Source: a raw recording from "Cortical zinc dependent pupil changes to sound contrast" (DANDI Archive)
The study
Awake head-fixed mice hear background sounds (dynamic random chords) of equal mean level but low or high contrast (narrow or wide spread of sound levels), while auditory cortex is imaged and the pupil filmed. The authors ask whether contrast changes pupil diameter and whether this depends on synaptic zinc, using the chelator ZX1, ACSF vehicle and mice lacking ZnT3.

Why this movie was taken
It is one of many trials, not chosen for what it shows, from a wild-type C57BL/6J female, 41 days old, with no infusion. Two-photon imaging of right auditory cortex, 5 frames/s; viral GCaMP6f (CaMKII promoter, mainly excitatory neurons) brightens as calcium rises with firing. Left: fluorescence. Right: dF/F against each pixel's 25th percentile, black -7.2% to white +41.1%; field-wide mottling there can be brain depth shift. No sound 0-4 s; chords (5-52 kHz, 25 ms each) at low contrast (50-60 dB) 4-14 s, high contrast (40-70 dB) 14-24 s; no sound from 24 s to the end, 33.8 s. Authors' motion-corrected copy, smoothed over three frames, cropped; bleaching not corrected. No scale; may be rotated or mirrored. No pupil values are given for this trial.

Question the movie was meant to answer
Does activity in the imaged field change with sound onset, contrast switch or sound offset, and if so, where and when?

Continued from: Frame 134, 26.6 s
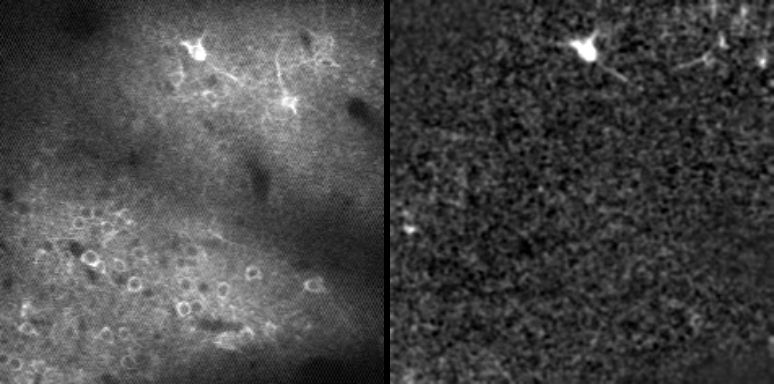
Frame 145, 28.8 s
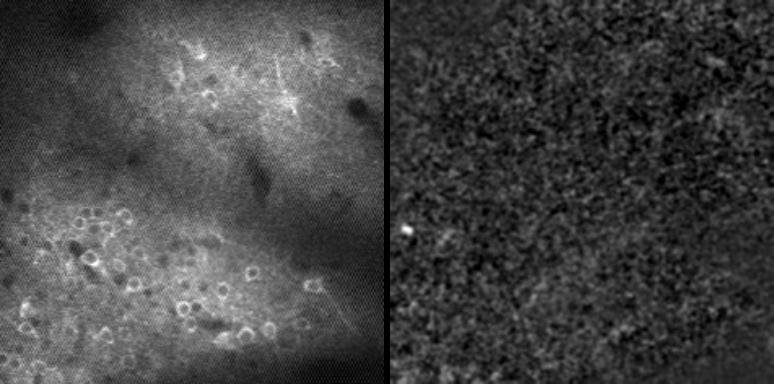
The excitatory neurons continue to fire sparsely and mostly one at a time in silence. The upper-group neuron's large calcium rise is already falling at 27.0 s, its longer dendrite-like process lost before its soma, and is in the noise by 27.4 s. Small dendrites can clear calcium faster than the soma, though focus may hasten both losses.

As it recovers, a ring-shaped neuron near the lower group's far end takes its turn: its soma is faintly raised at 27.4 s, strongest at 27.8 s, weaker at 28.0 s and gone by 28.4 s, probably a short burst. The compact structure at the lower group's edge, nearly lost at 27.4 s, rises again to a peak at 28.4 s and stays bright at 28.8 s, suggesting repeated firing. The crescent-shaped cell, dark throughout the sound, also regains its signal, reaching about 20% near 28.2 s. It may be active only in silence, or the tissue may have returned to its earlier depth.

The branched process breaks into spots and fades as lower-group rings sharpen and the far-end cell's long process reappears, which still favours depth shift there. These staggered events, over 3 s after offset, look spontaneous.

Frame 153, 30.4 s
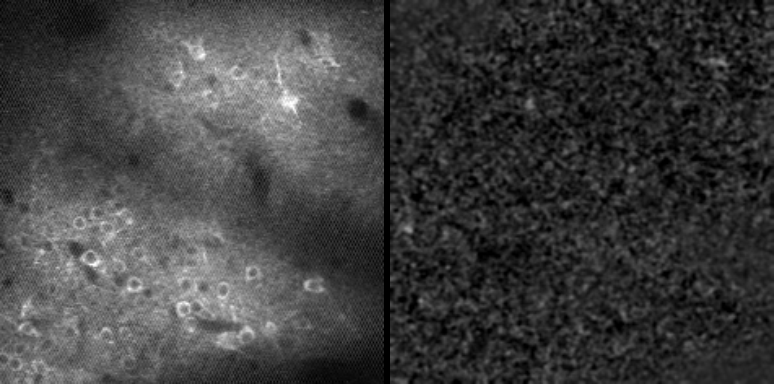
The excitatory population settles back toward baseline in silence, with no new strong burst and no coordinated event by 6.4 s after sound offset. The compact structure at the lower group's edge stays bright through 29.4 s, drops by 29.6 s and is only weakly raised to 30.4 s. Repeated spikes followed by calcium clearance would give this plateau and fall.

The crescent-shaped cell beyond the process-bearing neuron, the one active before the sound, strengthens again to about 29.8 s and then weakens. The elongated spot near the vessel, also raised before the sound, faintly returns with it. Both may be neurons that fire mainly in silence, but their joint return would also follow if the tissue came back to its pre-sound depth. Focus clearly shifts by 30.2 to 30.4 s: an upper-group ring appears, the process-bearing neuron and its process become fuller, and the lower far-end cell's long process fades. A faint patch in the dim zone beside the upper group at 30.4 s may be a cell starting to fire, but it barely exceeds noise.

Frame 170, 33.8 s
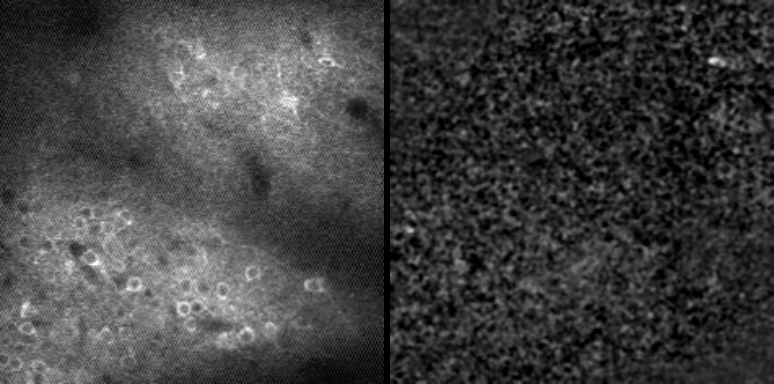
The excitatory neurons end the trial as they began it, with sparse local activity in silence and no coordinated event. The crescent-shaped cell beyond the process-bearing neuron, weak and fluctuating until 31.8 s, peaks at about 30% between 32.2 and 32.6 s and stays moderately raised to the end. Its level is again like that before the sound, probably from repeated calcium entry, though focus may contribute. The compact structure at the lower group's edge peaks again near 32.4 s, is nearly lost by 33.4 s and returns at the end. The dim-zone patch at 30.4 s is gone by 31.0 s, so it was probably noise.

A slight diffuse rise returns to the lower neuropil from 33.2 s, and by 33.8 s the process-bearing neuron blurs and the far-end cell loses its long process, so depth can raise the diffuse signal without a sound transition. It amounts to only 1 to 2%, well below the changes at the switch and around offset. In this trial, then, sound onset evokes no population rise, the switch a small one followed by a raised plateau, and offset the largest; how much of each is neural rather than depth remains open.

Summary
Excitatory auditory cortical neurons receive sound-driven input through the thalamus and local circuits. Their spikes admit calcium, which GCaMP6f reports. Individual somata fired sparsely and at staggered times, while the neuropil around them changed more broadly.

In initial silence, one lower-group neuron burst at 0.6 and 2.4-2.6 s, and a crescent-shaped cell was raised until just after sound onset. During low contrast, a dim neuron beside the upper group peaked at 6.6-6.8 s and declined slowly. Diffuse lower-group signal rose at the switch (13.8-14.2 s) and stayed near 5% until 23 s. One near-end neuron flashed at 14.2 s, and a lower-group neuron, weakly active since 5.6 s, fired harder from about 15 to 21 s.

The largest event surrounded sound offset: diffuse signal climbed from 23.4 s, peaked near 10% at 24.2 s and had largely gone by 25.2 s, with up to five somata or other sites active together. Isolated bursts followed in silence, notably at 26.6 and 27.8 s. Repeated depth shifts brought rings and processes in and out of focus.

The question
The movie answers partly. Sound onset brought no field-wide rise; instead the crescent-shaped cell and a dim neighbour lost their signal between 4.0 and 4.8 s, and the crescent cell regained it only after the sound. The contrast switch brought a small rise, strongest in the lower-group neuropil, and a plateau lasting through high contrast. Offset brought the strongest response, field-wide in neuropil and strong in the near-end neuron (from about 24.0 s), the dim-zone neuron and the dim neuron beside the upper group (both from 24.2 s).

Real network activity is supported by other recordings in the study: both other low-to-high trials brighten around the switch, and three of five show a clear offset rise. However, the rises here began about 0.2 s before the switch and 0.6 s before offset, only partly explained by smoothing, and depth shifts accompany them. One trial, with contrast order fixed, cannot establish contrast sensitivity.

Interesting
1. The near-end neuron burst at the switch, at 19.0 s and most strongly at offset. It may respond to sound transitions, but the burst 5 s from any transition argues for irregular firing with an offset preference at most. Confidence is high that it is one cell, low for the response. Repeated trials with jittered switches would test it.

2. The crescent-shaped cell was raised in silence and dark throughout the sound, as a sound-suppressed neuron would be (such cells are known, PMC2214813). Its nucleus stayed visible, but tissue depth also changed at onset and after offset. Confidence is moderate. Repeated trials and a calcium-insensitive second label would separate these.

3. Depth shifts are shared by both cell groups and cluster near sound onset, switch and offset, so the animal may move or change arousal at transitions, which could also change firing. Confidence is fairly high for depth shift, low for its cause. Alignment with pupil and movement records, plus volumetric imaging, would show how much of the diffuse signal is neural.

